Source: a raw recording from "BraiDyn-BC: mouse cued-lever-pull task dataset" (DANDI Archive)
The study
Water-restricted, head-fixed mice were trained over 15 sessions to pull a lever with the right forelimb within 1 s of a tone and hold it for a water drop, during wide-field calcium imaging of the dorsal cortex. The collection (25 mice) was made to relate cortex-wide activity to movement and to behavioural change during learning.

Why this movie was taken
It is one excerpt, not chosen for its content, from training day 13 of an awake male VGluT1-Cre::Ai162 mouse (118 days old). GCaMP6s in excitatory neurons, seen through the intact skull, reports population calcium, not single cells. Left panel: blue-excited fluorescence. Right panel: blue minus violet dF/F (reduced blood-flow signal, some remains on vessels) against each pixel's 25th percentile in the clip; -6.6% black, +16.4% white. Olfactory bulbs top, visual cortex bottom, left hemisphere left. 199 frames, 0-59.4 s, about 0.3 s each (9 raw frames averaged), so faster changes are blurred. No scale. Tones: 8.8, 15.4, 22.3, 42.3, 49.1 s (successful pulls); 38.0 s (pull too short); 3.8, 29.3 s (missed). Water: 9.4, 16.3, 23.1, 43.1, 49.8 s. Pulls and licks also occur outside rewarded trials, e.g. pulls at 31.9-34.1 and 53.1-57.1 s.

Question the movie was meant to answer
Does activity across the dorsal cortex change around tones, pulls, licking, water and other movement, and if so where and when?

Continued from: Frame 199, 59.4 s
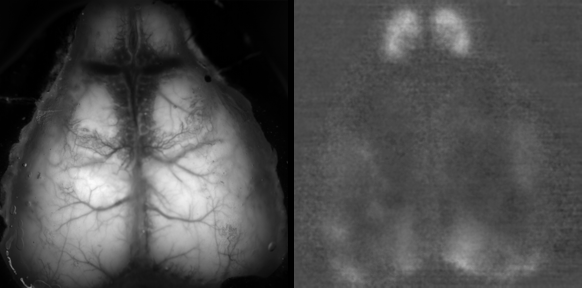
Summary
Excitatory neurons across the dorsal cortex alternate between low-calcium lulls and broad bilateral activation, and this alternation follows body movement closely: in 2 s steps the mean cortical signal correlates with the load sensor at r = 0.88. Shared thalamic, callosal and arousal-related drive, motor commands and feedback probably combine. Activity present at 0.0 s falls to a lull by 2.1-3.3 s as the mouse falls still. Near-global activation then accompanies each rewarded trial (about 9.3, 15.9-16.5, 22.8-23.1, 42.9 and 49.8 s) and the too-short pull (38.7-39.0 s). It also follows the second missed tone (29.7-30.3 s), when the mouse licked and pulled too late, and recurs with unrewarded licking and pulling (31.8 and 53.1 s).

Frontal motor calcium usually falls first, even while pulls or holds continue (11-12, 33.3-33.9 and 55.2-55.8 s). Medial parietal cortex persists longer, often on the right, and tends to rise again near lever release. Posterior visual activity sometimes follows (13.5, 24.3-24.9 and 41.4 s), but dims at 46.5 s, so no fixed front-to-back wave exists. After the last pull the cortex quiets, then visual areas rise at 59.1-59.4 s. Olfactory bulb calcium trails the cortex by about a second, perhaps with sniffing.

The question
The movie answers this partly. Activity clearly changes around pulls: frontal, somatosensory, parietal and medial cortex rise on both sides within about a second of rewarded tones. The rise often starts before the lever moves (15.9 s for a pull at 16.1 s; 22.5 s for 23.0 s; 42.6 s for 43.0 s), so pull feedback cannot start it there; preparation, arousal or small movements could. Water is not needed, since rises precede it or occur without it (39.0 and 53.1 s). Tone alone did little: the 3.8 s miss, with no lick or pull, gave only a small right posterolateral focus, possibly auditory, while the broad response to the 29.3 s miss came with licking and a late pull. Licks overlap pulls almost throughout, so licking cannot be separated from pulling, nor either from arousal. In other mice movement-related activity is likewise widespread across dorsal cortex (PMC8324299). Midline rises are partly suspect because sharp vessel signals accompany many of them, and these appear to be present in the violet-excited signal too.

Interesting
1. Posterior visual cortex forms partial rings around a lower centre, on the right at 13.5 and 24.3-24.9 s and with left foci at 41.4 s. Higher visual areas might be active around a quieter primary area. The ring can appear while the mouse still holds and licks (24.3-24.9 s), so it does not simply mark movement ending. The pattern is fairly clear, its cause uncertain. Retinotopic mapping with eye and pupil video, and repetition in darkness, would test it.

2. Left parietal cortex is briefly stronger, by one to three per cent, around three of five rewarded pulls (23.1, 42.9-43.8 and 49.8 s), then the right often dominates. Parietal calcium rises a second time near lever release (11.7, 18.6, 25.4, 44.6 and 52.4 s). Right-limb feedback could give way to release, posture or left-limb input. Confidence is low to moderate; forelimb mapping, four-limb tracking and left-limb pulls would test this.

3. The olfactory bulbs rise and fall after the cortex, lagging about 1.2 s (r about 0.75), which makes them look strong as cortex quiets (13.5 and 46.5 s) and low before several tones (15.0, 21.6, 28.5 and 48.0 s). The same lag recurs in this mouse on training day 5, and a shorter one in another mouse. Their swings are present in the blue-excited fluorescence and fall no faster than GCaMP6s can clear (PMC4177405), so they are probably mostly calcium. Rapid sniffing alters mitral and tufted firing even without odour (PMC6306510), so sniffing that outlasts movement is a plausible cause. The lag is clear, the cause is not; respiration recording and GFP control mice would test it.

